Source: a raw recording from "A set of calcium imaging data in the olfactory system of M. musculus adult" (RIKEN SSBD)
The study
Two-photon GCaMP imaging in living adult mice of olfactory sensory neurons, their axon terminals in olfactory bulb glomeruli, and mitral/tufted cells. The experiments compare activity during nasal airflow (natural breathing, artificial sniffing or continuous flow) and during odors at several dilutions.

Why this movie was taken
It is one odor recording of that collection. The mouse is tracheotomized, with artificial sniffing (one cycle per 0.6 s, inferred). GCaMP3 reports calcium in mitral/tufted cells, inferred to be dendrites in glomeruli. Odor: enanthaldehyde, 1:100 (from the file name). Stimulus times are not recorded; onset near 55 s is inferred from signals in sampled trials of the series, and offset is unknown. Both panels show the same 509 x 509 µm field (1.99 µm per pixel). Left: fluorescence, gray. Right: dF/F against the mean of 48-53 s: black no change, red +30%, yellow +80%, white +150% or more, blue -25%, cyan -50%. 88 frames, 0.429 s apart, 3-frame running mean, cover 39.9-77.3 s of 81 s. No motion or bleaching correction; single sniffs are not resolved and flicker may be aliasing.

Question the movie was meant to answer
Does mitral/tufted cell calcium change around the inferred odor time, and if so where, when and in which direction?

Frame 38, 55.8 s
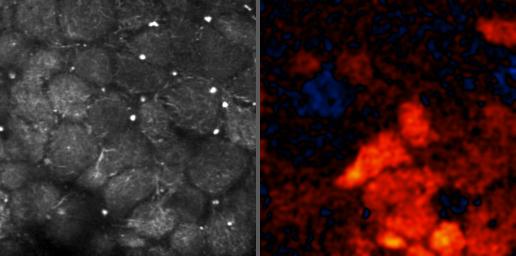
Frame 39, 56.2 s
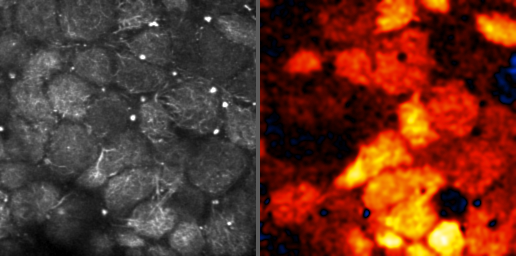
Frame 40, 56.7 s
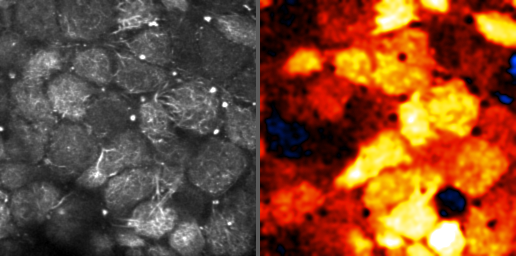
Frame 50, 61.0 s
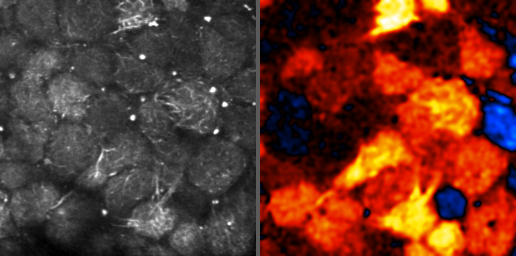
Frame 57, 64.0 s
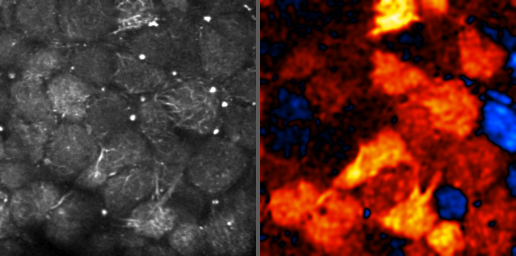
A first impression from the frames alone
Brief excitation turns into flat suppression that outlasts the odor response by about 10 s. Seen: tuft calcium rises to about +30%, crosses below reference at 58.8 s, reaches about -23% by 61.0 s and stays near -25% to the end, even though neighbouring excitation fades and other suppressed glomeruli recover. The notes record loss of its sniff rhythm and recurrence in two repeats. Inference: the flat level suggests a floor, as if ongoing airflow-driven input were fully silenced; prolonged inhibition is the alternative. Persistence after the collapse could mean retained odor antagonizing or desensitizing its receptor neurons, or lasting presynaptic inhibition.

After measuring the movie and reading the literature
An odor silences one glomerulus past its end
In one mouse, a strong odor excited one relay station of the olfactory bulb for about three seconds, and then, in all three recorded trials, the station lost its measurable sniff rhythm and fell to nearly the same low brightness, where it stayed for at least nine seconds after the neighboring response had collapsed.

The tests that would settle the cause cannot be made with these files: there is no airflow pause, no axon or glutamate imaging, and no recording long enough to see recovery. What follows concerns one glomerulus, in one field, with one odor, in three of three trials.

Each glomerulus gathers the axons of sensory neurons carrying one receptor, and artificial sniffs alone drive some of them. Can an odor remove that ongoing drive, and for how long?

The observation holds. In the main movie the right-edge glomerulus rises to +28%, crosses its reference between 58.3 and 58.8 s, reaches -21% by 60.9 s and is still at -24% when the film ends. Both repeats show the same sequence, with late levels near -18% and -31%. The neighbor's response collapses near 68 s, at least 9 s before the film ends.

Two measurements add to this. The different percentages conceal nearly one end point: starting brightness of 0.166, 0.198 and 0.210 becomes 0.123, 0.126 and 0.124, and trial spread falls from 11.5% to 2.0% while the field median is unchanged. And the sniff rhythm, aliased to 0.664 Hz, drops to noise in three of three trials. The running average and color scale act equally on both periods and on other glomeruli, so they cannot create this difference.

Several results limit the claim. This is not the only place: of 20 rhythmic regions, three outside this glomerulus also keep a quarter or less of their rhythm after odor, one of them already losing it during odor. A bottom-edge glomerulus also converges and stays low, so the statement that other suppressed glomeruli recover is only partly right; a hexagonal one does recover. The level is not perfectly flat: a step at 68 s follows field haze, and the main movie later rises by about 8% of the loss.

Seen, therefore, is loss of measurable rhythm and convergence to a common level. That this means no remaining drive is inferred (0.8 as a floor for GCaMP3, which reads low calcium poorly). That sensory input has stopped is the likeliest cause (0.5), with the first excitation favoring adaptation or firing block over pure antagonism; inhibition of the tufts would look alike.

The nearest paper opened, PMC8059884, already reports biphasic responses and suppression accompanied by reduced glutamate. What I did not find is the common level with loss of sniff rhythm past the odor. The probable source paper, and two close ones, could not be opened. I score it a new case of a known kind.

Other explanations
1. Strong lateral or feed-forward inhibition of the tufts (0.3). For: it can silence tufts, and the bottom responders stay active to 77 s. Against: the adjacent large responder has collapsed, and the hexagonal glomerulus beside the still-active group recovers.
2. Presynaptic inhibition of axon terminals (0.12). For: removes rhythm with sensory neurons firing. Against: usually short and partial (established knowledge, untested here).
3. Pure antagonism or inverse agonism (0.05). Against: excitation of +28 to +35% first, in 3 of 3 trials. Weak early agonism keeps it open.
4. Indicator floor (0.35, compatible with all of these): GCaMP3 bottoms out while some input remains; gives the same convergence and loss of rhythm.
5. Artifact (0.02). Motion, clipping, edge: checks. Processing: the 3-frame mean attenuates the 0.664 Hz alias, but equally before and after, and cannot remove it in one place only; dF/F scaling is avoided by using the left panel; non-overlapping means give the same late level. An unsubtracted offset changes the percentages, not the agreement of absolute levels.

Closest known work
Nearest opened: PMC8059884 (passages), glutamate imaging on mitral/tufted dendrites. Biphasic excitation and suppression in 3.5%, pure suppression in 7.2% of glomerulus-odor pairs; suppressive tuft calcium often accompanied by reduced glutamate, attributed to adaptation, receptor inhibition or loss of external tufted drive. Same: biphasic response and proposed loss of drive. Left as new, in the passages read: one final level from different baselines, with sniff rhythm lost well past the odor.
PMC8474650 (opened at passages): two-photon tuft glomeruli, 62/500 with complex dynamics including suppression and off-increase then suppression. Differs: no floor or rhythm test in the passages read.
PMC4585128 (opened at passages): 30 s odor lowers later responses for minutes, peripheral origin. Differs: evoked responses, not resting level.
PMC13116878 (opened at passages): unequal basal glomerular activity, partly airflow-driven, permitting odor-evoked decreases. Differs: no such time course in the passages read.
PMC8369031 (opened at passages): review of adaptation, citing Lecoq et al. 2009 on peripheral adaptation at high concentration. That paper (PMC6666444) and Patterson et al. 2013 on odor afterimages (PMC3761593) could not be opened.
PMC7335155 (opened at passages): antagonism in sensory neurons for mixtures.
PMC11908152 (opened at passages): non-monotonic tuft responses in high-affinity glomeruli, explained by inhibition.
PMC6597857 (opened at passages): inhalation-linked suppression in mitral/tufted cells, rare at low inhalation rate; no lasting floor in the passages read.
PMC3610170 (opened at passages): tuft imaging awake and anesthetized; nothing on this in the passages read.

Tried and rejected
Motion or drift: rejected. Clipping and edge effect: rejected. Stopped airflow: rejected, since most other rhythmic regions keep their rhythm. Step at 68 s as a second physiological event: better explained as haze from the fading field. Uniqueness: rejected. A patch scan, not aimed here, found trial spread collapsing most in this glomerulus and a bottom-edge one near x 152, whose baseline rhythm is too weak to test; and rhythm is lost after odor in three other regions. Exact flatness: not claimed, because the main movie rises slightly. One script returned no output and was rerun.

